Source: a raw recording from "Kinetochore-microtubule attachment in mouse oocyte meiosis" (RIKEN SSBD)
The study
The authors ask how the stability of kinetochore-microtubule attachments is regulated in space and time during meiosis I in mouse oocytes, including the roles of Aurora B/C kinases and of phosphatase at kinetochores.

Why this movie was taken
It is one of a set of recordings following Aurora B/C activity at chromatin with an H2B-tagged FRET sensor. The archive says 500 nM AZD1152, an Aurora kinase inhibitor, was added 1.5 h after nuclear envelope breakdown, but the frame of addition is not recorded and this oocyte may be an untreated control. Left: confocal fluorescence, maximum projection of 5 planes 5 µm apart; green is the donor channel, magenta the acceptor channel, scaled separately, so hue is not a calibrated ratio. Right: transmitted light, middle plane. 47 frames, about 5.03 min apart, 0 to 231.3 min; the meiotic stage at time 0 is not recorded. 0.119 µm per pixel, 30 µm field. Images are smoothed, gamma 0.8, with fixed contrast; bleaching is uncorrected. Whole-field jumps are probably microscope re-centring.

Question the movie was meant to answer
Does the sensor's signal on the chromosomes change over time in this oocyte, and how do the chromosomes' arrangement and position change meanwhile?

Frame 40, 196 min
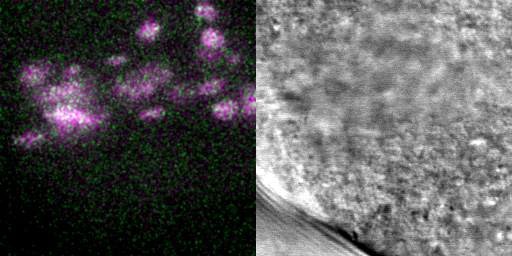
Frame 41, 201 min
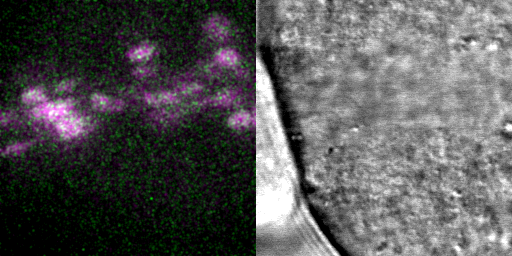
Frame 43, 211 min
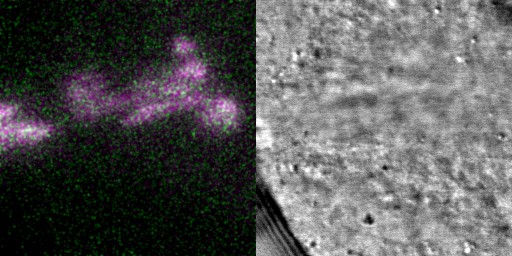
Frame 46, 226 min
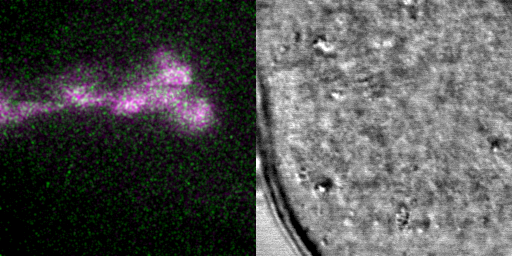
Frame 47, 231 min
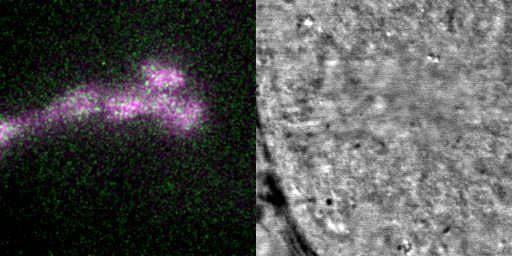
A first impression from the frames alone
Chromosomes that never formed a plate are drawn into one continuous axial chain within about 10-15 min. Frames: bodies are still dispersed at 196 min, drawn out along one axis at 201 min, streaked at 211 min, and joined by apparent strands at 216-231 min. Scattered, partner-exchanging behaviour lasted over 2.5 h before this, so the change is switch-like. Inference: anaphase entry with uncorrected attachments, leaving lagging or still-linked chromosomes stretched between poles. Abrupt spindle elongation or bending, with overlap in projection, remains possible.

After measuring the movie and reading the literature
Scattered egg chromosomes gather along one line
In two of four mouse egg cells filmed, chromosomes that had stayed scattered for about three hours gathered along one line within 15 to 25 minutes, probably because the cell began to divide before they were lined up, although neither the start of division nor the cause was tested.

What is not shown comes first. The 'continuous chain' is not established. Separate, unstretched bodies given the measured blur and crowded into the final outline join at 0.31-0.46 of peak brightness; the real frames join at 0.32-0.38. The same simulation matches the scattered frames, so the control works. Projection and smoothing could therefore have made the chain. Nor was anaphase tested: there is no spindle, securin, cyclin B1 or kinetochore marker, and no oocyte known to be untreated.

What is seen is a gathering onto one axis. After about three hours of scatter, the spread across the axis fell from 4.5 ± 0.4 µm to 2.5 µm at 201 min and 1.8 µm at the end, and the axis ratio reached 4.6, beyond any other movie. It starts at 181-191 min and takes 20-25 min, slower and earlier than first reported. From 211 min the cortical end is out of the picture, so it is not the whole set.

It occurs in 2 of 4 oocytes. In L21 scattered chromosomes gather within about 15 min while a protrusion rises from the cortex. L23 divides from a compact set and L18 does not divide.

The likeliest cause is anaphase I with unaligned chromosomes, about 72%. Several measurements speak against certainty. Narrowing of similar size occurs in L18 without division, and in L23 from one frame to the next through a change of view. Summed acceptor signal rose 1.8-fold during the gathering, so chromatin moved into the sampled planes and reorientation may contribute, about 18%. No clear polar body was seen in L13.

Whether the inhibitor is responsible is inferred. L13's sensor ratio doubled early as donor signal halved and acceptor held, which suggests drug addition, but only 1 of 4 movies shows this step, and L21 gathers without it. Mis-attachment and linked homologues are untested.

The biology is known. The nearest paper opened, PMC3937256, blocks Aurora B and C and finds lost BUB1, separated homologues despite misalignment, and polar bodies that start and retract, likened to AZD1152. A review reports premature segregation (PMC4534787). What remains new is a finer time course in two oocytes. The source paper could not be read beyond its abstract. A tubulin and cyclin B1 recording with close planes and a wider field would settle the rest.

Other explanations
1. Spindle elongation, rotation or reorientation lines the chromosomes up without anaphase, about 18%. For: planes 5 µm apart, no spindle marker, summed signal up 1.8-fold, and a one-frame 1.9 µm change in L23 from view or focus. Against: the change goes on narrowing for about 50 min and does not reverse; axis ratio 4.6 exceeds any other movie; L21 pairs it with a protrusion.
2. Late congression, a plate seen edge-on, about 5%. For: L18 gathers into a clump with no anaphase. Against: the line runs inward from the nearby cortex, spans over 21 µm and leaves the field.
3. Clumping in a dying or damaged cell, about 5%. For: signal rises late in L13, L21, L23 and also in non-dividing L18. Against: cytoplasm and outline look ordinary to frame 47.
4. Projection, smoothing or cropping. It cannot by itself narrow the set steadily over ten frames, but it can make the continuous-chain look and cropping hides the true length.

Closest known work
Nearest: PMC3937256 (opened by passage). Oocytes with dominant-negative AURKC, blocking B and C, lose kinetochore BUB1, contain misaligned univalents (read there as active APC/C), and start then retract polar bodies, 'reminiscent' of ZM447439 and AZD1152. Same: division proceeds despite misalignment. Differs: genetic block, 20-min live imaging, no axial collapse in the passages read. Left as new: only the 5-min time course of the collapse in 2 oocytes.
PMC4534787 (review, opened by passage): loss of Aurora B/C activity gives misalignment, premature segregation and cytokinesis failure, partly recapitulated by AZD1152; no time course in the passages read.
PMC11461192 (opened by passage): a minority of AURKA/B-deficient oocytes extrude polar bodies despite severe misalignment.
PMC2765619 (opened by passage): Bub3 depletion gives straggled and lagging anaphase I chromosomes, with cyclin B nearly absent.
PMC2995614 and PMC2912347: tried, not in the open collection.

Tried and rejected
Joining of segmented pieces as proof of continuity: rejected by simulation with a working control. First simulation: its control failed, because truncated spots never joined. Short-axis narrowing as a sign of anaphase by itself: rejected, as L18 and L23 show falls or steps of similar size without it. Chromosomes per pole and chain length: not measurable, left end cut from frame 43. Axial profiles: plot scale clipped the peaks. A ratio step in L21, L23 or L18: none. L23 as a clear control: not assumed, since its polar body is no longer visible by frame 43, though it may have left the plane. Blank L18 frame 26 ignored.

